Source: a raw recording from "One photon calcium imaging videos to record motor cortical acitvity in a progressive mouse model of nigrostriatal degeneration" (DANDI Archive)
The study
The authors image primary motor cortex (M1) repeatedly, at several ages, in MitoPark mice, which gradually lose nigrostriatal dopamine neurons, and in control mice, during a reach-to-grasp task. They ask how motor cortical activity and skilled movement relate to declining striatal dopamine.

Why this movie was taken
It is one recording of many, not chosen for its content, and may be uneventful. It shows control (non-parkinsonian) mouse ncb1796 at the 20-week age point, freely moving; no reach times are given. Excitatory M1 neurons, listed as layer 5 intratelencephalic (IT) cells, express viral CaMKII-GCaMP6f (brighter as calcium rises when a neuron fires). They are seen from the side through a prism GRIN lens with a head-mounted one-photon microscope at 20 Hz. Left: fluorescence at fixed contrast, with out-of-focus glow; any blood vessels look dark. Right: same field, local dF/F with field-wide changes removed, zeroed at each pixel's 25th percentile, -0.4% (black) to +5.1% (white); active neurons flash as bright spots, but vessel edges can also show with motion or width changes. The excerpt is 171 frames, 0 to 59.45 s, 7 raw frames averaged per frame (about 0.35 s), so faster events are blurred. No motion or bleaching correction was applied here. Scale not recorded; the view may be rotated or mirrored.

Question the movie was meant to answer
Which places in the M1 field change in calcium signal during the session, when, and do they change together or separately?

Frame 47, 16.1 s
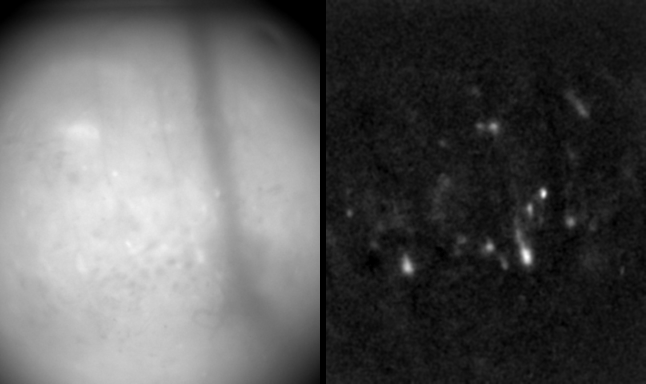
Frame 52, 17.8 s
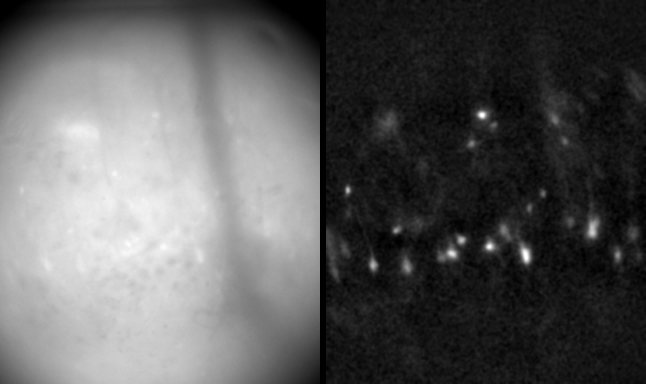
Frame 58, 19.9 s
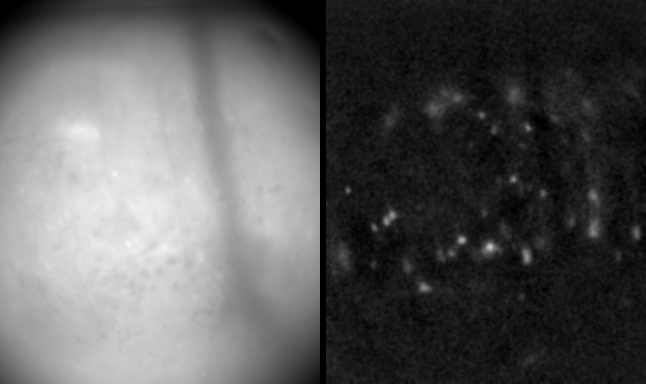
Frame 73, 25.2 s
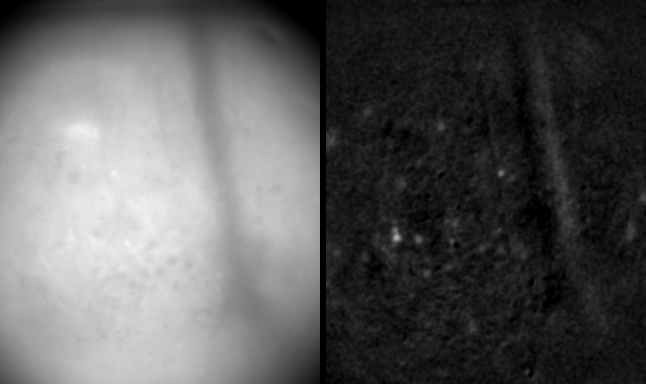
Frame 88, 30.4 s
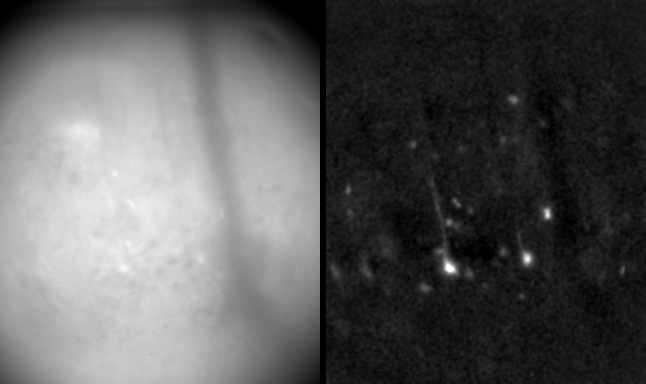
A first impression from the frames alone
Population lulls fall beside tissue-displacement episodes, which recur roughly every 12-14 s mid-movie. Seen: vessel bands and embossing appear near 11.5, 25.2, 38.5-39.2 and 51.1 s. The near-silences in the notes fall near 12, 24.5, 39.5 and 51.8 s, so each lull is within about a second of a displacement. The notes list both series but do not connect them. The pattern is not universal: displacement at 0-0.7 and 57.7-59.5 s accompanies strong activity. Inference: a repeated behaviour such as a posture change, or the pause between two movements, may move the brain while this excitatory population is quiet, and a different behaviour may occur at the two ends. Four episodes is a small number, and a focus change during displacement could itself dim the cells.

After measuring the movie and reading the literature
Brain shifts and quiet spells: link not established
In a one-minute recording from mouse motor cortex, activity was lower after all five small image shifts in the middle of the clip, but equally large shifts at the two ends came with the busiest moments, some quiet spells had no shift, and five other recordings did not clearly repeat the link.

What could not be tested comes first: no behaviour video, reach times or raw 20 Hz frames were available, so the cause of either the shifts or the quiet spells is untested. The test that could be run on this clip, all displacement episodes against activity, came out against a general link (14.4 sites against 13.3 expected, p_low=0.72; r=0.16, p=0.32).

Motor cortex in a freely moving mouse does not fire steadily: groups of cells brighten for seconds and fade, while the image sometimes shifts slightly. The first reader saw four quiet spells beside four shifts and suggested one behaviour behind both.

The shifts are real. Registration finds seven episodes above 0.35 pixel, at most 0.69 pixel, six of them in the same horizontal direction. The bright vessel bands and embossed texture are the display's response to them. Three of the four quiet spells are real; at 39.5 s, 11-13 sites stay active.

The pairing is partial. Activity fell after five of five mid-clip shifts, a result expected by chance 2% of the time and stable over most activity thresholds, though the window was chosen with the dips in view. Against it, the two shifts at the ends accompany about 31 and 21 active sites; two of five low-activity runs have no shift above threshold; and in three of four chosen cases activity was already falling. The 12-14 s spacing leaves out the episode at 42.3 s and those at the ends.

Could the shifts merely hide cells? Probably not. Static dark spots keep their contrast (1.009 versus 1.000; a test blur gives 0.90), and simulated shifts push none of 104 sites over threshold. Fading was faster than usual around 23-25 s, but in five cells and one cell, so a small out-of-plane movement is not excluded.

Five other movies give no clear repeat: activity dropped after 23 of 39 shifts, near the base rate. Four lean toward lower activity after shifts and one goes the other way; pooled p is 0.04, threshold-dependent and uncorrected. Short clips are weak: a halving of activity would be detected a third of the time, so absence is not proven either.

The passages I read of the source preprint do not compare shifts with quiet spells. Movement-induced image shake (PMC9265215) and activity differences between moving and resting (PMC5383702) are known.

Verdict: real shifts, three real dips, no established link. A shared behaviour stays possible at about one in three.

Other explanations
1. Weak behavioural coupling (posture change or pause, with less recruitment after the shift): about 32%. For: 5 of 5 mid-clip drops, p=0.02; removing motion-sensitive sites leaves the pooled result (p=0.039). Against: threshold- and window-dependent, several statistics tried; absent when the 2 end episodes are counted; 23 of 39 elsewhere; new-onset rate vs displacement r=-0.19, p=0.15 in main, pooled p=0.20.
2. Focus change dims the cells: about 5%. Against: contrast of static dark spots 1.009 during displacement vs 1.000+-0.016 at rest, while a 0.8 px test blur gives 0.90; cells active at onset fade near the ordinary course for frames 34, 111 and 146. For, or undecided: the fade at frames 68 and 73 is faster (0.45 and 0.54 where baseline median is 0.72), with only 5 and 1 cells; contrast falls slightly at frames 112-113 (0.972-0.980); out-of-plane shifts that spare the dark spots are not excluded.
3. Lateral shift or display subtraction creates the dips: about 3%. Simulated shifts push 0 of 104 sites over threshold in main and none in any of the five others; dips survive registration. The vessel bands and embossing themselves are this artefact.

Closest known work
Nearest: PMC5383702 (opened, passages): M1 layer 5 bulk calcium in freely moving mice is frequent when moving (0.32 Hz) and sparse at rest (0.08 Hz), and tracks head movement; same area and state dependence, but no tissue shift, and movement goes with more activity. PMC13252005 (opened, passages): same data; cells down-modulated at grasp are a possible relative of quiet spells; no displacement analysis in passages read. PMC9265215 (opened, passages): animal movement shakes one-photon head-mounted images and creates false transients; same artefact, but added events rather than missing ones. PMC7318612 (opened, passages): z-motion in locomotion changes fluorescence in head-fixed two-photon imaging. PMC12214772 (not opened, abstract only): brain motion confounds fluorescence. Left as new: only the timing of dips after shifts, which I did not find in print and which is not established here. The novelty label refers to the established parts, image shifts and state-dependent activity.

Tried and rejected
Phase correlation failed on the installed version; replaced by weighted gradient registration checked with a known shift. Whole-clip correlation, rank correlation, new-onset rate and displacement speed show no robust relation in main. Focus loss and lateral shift tested with positive controls and repeated on motion-insensitive sites in all six movies. other3's r=+0.70 is reduced to +0.47 on motion-insensitive sites, so embossing explains part, not all, of this opposite result. Could averaging or excerpting produce the finding? Averaging 7 raw frames blurs and underestimates fast shifts and could miss brief ones, so 'lull without shift' holds only for shifts lasting about 0.35 s; a one-minute excerpt of a 20-minute session can produce a chance pairing of 4-7 events; the 25th-percentile zero and 25 px blur subtraction hide field-wide dimming, so an overall change is not tested by site counts. Raw 20 Hz frames and behaviour were not available.

